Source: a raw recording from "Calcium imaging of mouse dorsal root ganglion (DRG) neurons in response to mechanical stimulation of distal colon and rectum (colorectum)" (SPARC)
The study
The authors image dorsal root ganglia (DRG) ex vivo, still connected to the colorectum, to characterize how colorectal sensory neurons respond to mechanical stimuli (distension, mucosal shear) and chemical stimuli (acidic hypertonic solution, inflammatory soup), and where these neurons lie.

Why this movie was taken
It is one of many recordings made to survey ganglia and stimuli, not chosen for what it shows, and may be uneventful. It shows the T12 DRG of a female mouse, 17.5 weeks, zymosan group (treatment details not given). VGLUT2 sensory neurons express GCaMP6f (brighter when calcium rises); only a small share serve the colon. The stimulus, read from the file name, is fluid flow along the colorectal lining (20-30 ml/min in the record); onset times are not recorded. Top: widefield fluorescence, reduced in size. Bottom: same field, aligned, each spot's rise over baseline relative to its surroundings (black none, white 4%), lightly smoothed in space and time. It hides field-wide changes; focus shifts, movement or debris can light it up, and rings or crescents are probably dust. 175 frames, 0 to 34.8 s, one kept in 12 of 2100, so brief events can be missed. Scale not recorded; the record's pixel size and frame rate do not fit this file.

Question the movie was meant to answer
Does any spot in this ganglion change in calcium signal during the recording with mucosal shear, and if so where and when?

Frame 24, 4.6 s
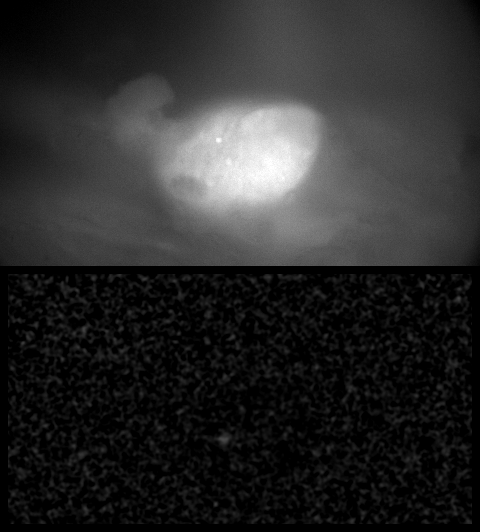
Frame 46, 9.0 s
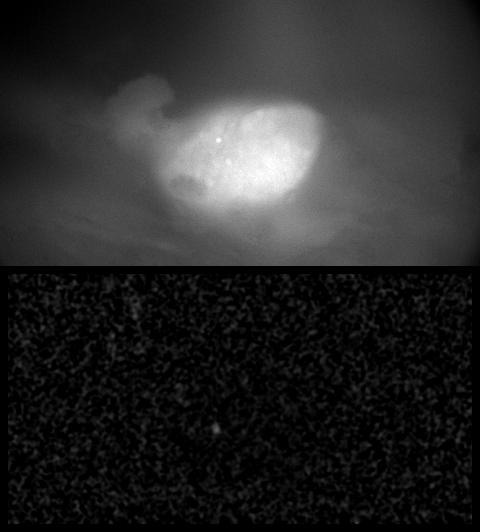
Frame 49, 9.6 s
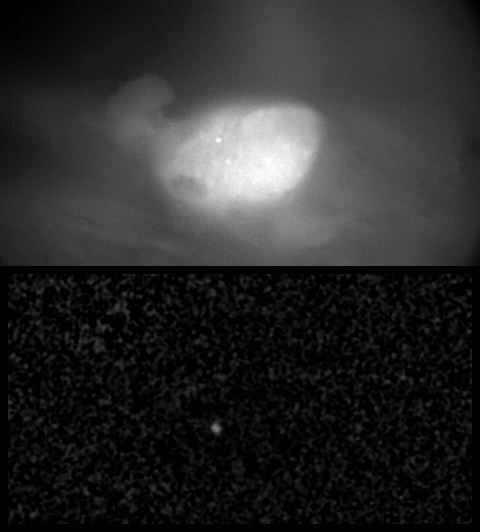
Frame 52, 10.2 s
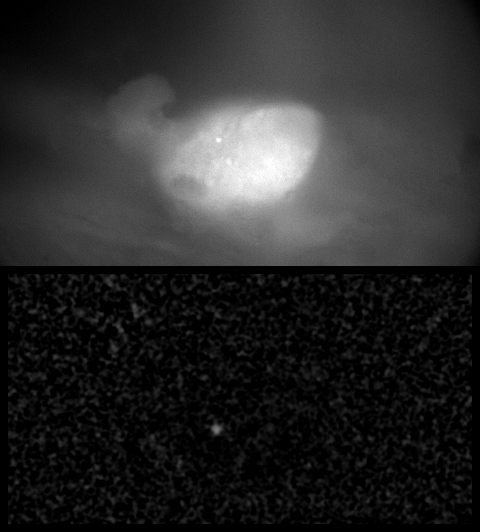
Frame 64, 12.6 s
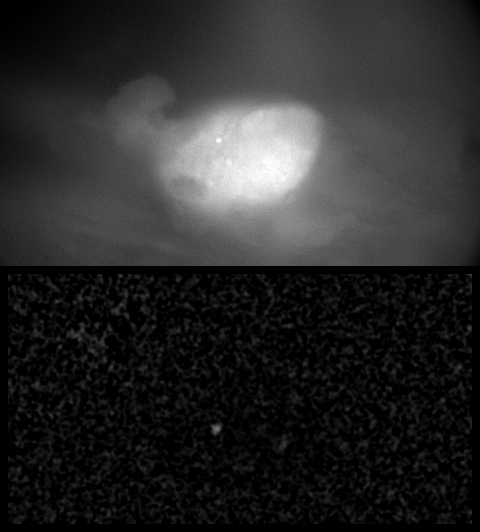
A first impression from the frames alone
One site makes a calcium transient, returns close to rest, then steps up and holds a nearly flat plateau for more than 20 s. Frames and earlier readings of the fluorescence: the site climbs from 3.6 s, peaks near 4% over the local glow at 5-6 s, sinks by 9 s, jumps to about 4.6% at 11.0-11.6 s and never falls back. The rise map keeps a small fixed spot there from about 12.6 s through most of the rest. Known: GCaMP6f in colorectal cell bodies usually recovers within 1-2 s (PMC6513768), so a plateau needs continued calcium entry. Inference: it could be a slowly adapting response to flow, sustained spontaneous discharge that may be sensitized in the zymosan group, or calcium entry or store release without spikes, in which clearance fails after a second load. The flatness is unusual for irregular firing, and the site looks smaller than the second neuron in the map. A bright particle that arrives, leaves and lodges again must therefore be excluded.

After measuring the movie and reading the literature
A sensory neuron's calcium signal locks high
One neuron-sized spot in a mouse ganglion brightened briefly, almost recovered, then brightened again within about a second and stayed almost level for the last 23 seconds of the recording; the rise is real, but it is one cell in one recording, its cause is untested, and ordinary firing could explain it.

The tests that would decide the cause - full-rate frames, known flow times, nerve block, measured indicator saturation - cannot be run on this file. What follows is one cell in one recording.

The described event is there. The site at (284,178) rises from 3.8 s to about 3.3% over its surround, falls to 0.5% by 9-10 s, steps up over about a second near 11 s, and stays between 4.3 and 3.8% to the end. Among 37 active sites in six movies, five step up and hold at least 10 s and two at least 20 s. One of those two, in a saline mouse, has a clipped centre, so I no longer use it as a clean comparison.

Processing did not create the rise. Drift is under half a pixel and simulated shifts give at most 0.25%; the spot keeps one round footprint with no sideways arrival. A site 0.4 pixels away is active in a second shear recording, a match expected by chance about once in a thousand. Pixels that never clip show the same plateau, and clipping simulated firing at this brightness barely smooths it. Clipping in raw frames and the keeping of one frame in twelve could still hide spikes.

Holding calcium for 23 s needs continuing entry (inference), because the signal otherwise decays in 3-4 s. Firing is the plainest source: in this preparation spikes fuse at several hertz. Flatness cuts both ways. Irregular firing at 1-10 Hz read linearly is too noisy; regular firing from 2 Hz fits, as does irregular firing through a strongly saturated indicator, but not a mildly saturated one at 2 Hz. The authors put shear-evoked spikes usually below 2 Hz, which counts somewhat against the firing account. Nor is the level perfectly flat: it drifts down, its fluctuation sits at the upper edge of silent tissue, and the rise map shows dips.

The site was active in two of two shear recordings and quiet in three of three labelled as probable distension, one of them borderline. Without stimulus times and with different focal depths this is a hint of a shear-preferring afferent, no more. The zymosan idea is untested: one saline movie has two of eight sites holding at least 10 s, too little to compare.

The nearest paper I opened, PMC6513768, reports the fused raised signal at 8 Hz. What is left as new is one long, level example. The source paper's text, on 12 male mice, does not describe it; its figures were not seen. I put ordinary firing at about 65%.

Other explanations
1. Calcium entry or store release without spikes, or failed clearance: about 17%. For: flatter than irregular firing with a linear indicator; clipping in this file does not account for that. Against: regular firing or indicator saturation gives the same flatness; recovery after the first transient was normal.
2. Clipping as the source of the flatness: about 5%. Clipping in this file is tested and too light, but clipping of raw 8-bit pixels before downsizing cannot be tested. That clipping can deform a trace is shown by the saline site's ring; this site has no ring.
3. Particle: under 2%. Same centroid, rise of about 1 s, no lateral entry, same position active in another recording.
4. Focus or registration jump: under 3%. A slow drift of about 0.3 px does coincide with 8-12 s, but simulated shifts give at most 0.25%; a focus change was not simulated.
5. Spontaneous discharge unrelated to flow: a sub-case of firing, not separable here.
6. Non-neuronal source such as a satellite cell: about 5%; round spot and VGLUT2-Cre expression argue against it.

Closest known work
Nearest: PMC6513768 (opened, passages read): same group and method in lumbosacral ganglia; single spikes resolved up to 4 Hz, at 8 Hz a fused raised signal. Left as new: only an example of an unusually long, level hold after a recovering transient in one T12 cell. The passages I read do not contain the first reader's '1-2 s recovery' statement.
PMC7991386 (opened, parts): same preparation, stimulus and indicator; baseline rises with stimulation above 0.5 Hz. Differs: no 20 s hold in the text read.
PMC11017743 (opened, passages): lidocaine on the nerve silences spontaneous ganglion activity in inflamed skin and reveals the true baseline. Differs: skin, in vivo, GCaMP6s.
PMC6709205 (opened, passages): more than 50 action potentials can add a plateau in the decay. Differs: parvalbumin neurons, GCaMP6s, electrical trains.
PMC11024818 (abstract only): satellite glial calcium signals. Differs: cell type.

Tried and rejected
Lyr2_3_S as simultaneous second plane: rejected, best correlation 0.33. Drift: rejected by simulated shifts. Particle: rejected. Clipping in this file as cause of flatness: rejected by clip-free pixels and clip injection. Flatness as proof against spiking: failed for regular firing and a saturated indicator. My first claim that plateaus are clear in 3 of 5 other movies: narrowed to 2 of 5 with a fixed 10 s rule. My first use of the 30 s saline plateau as a clean comparison: withdrawn, its centre clips. Literature searches found no report of this exact event in openly licensed text.

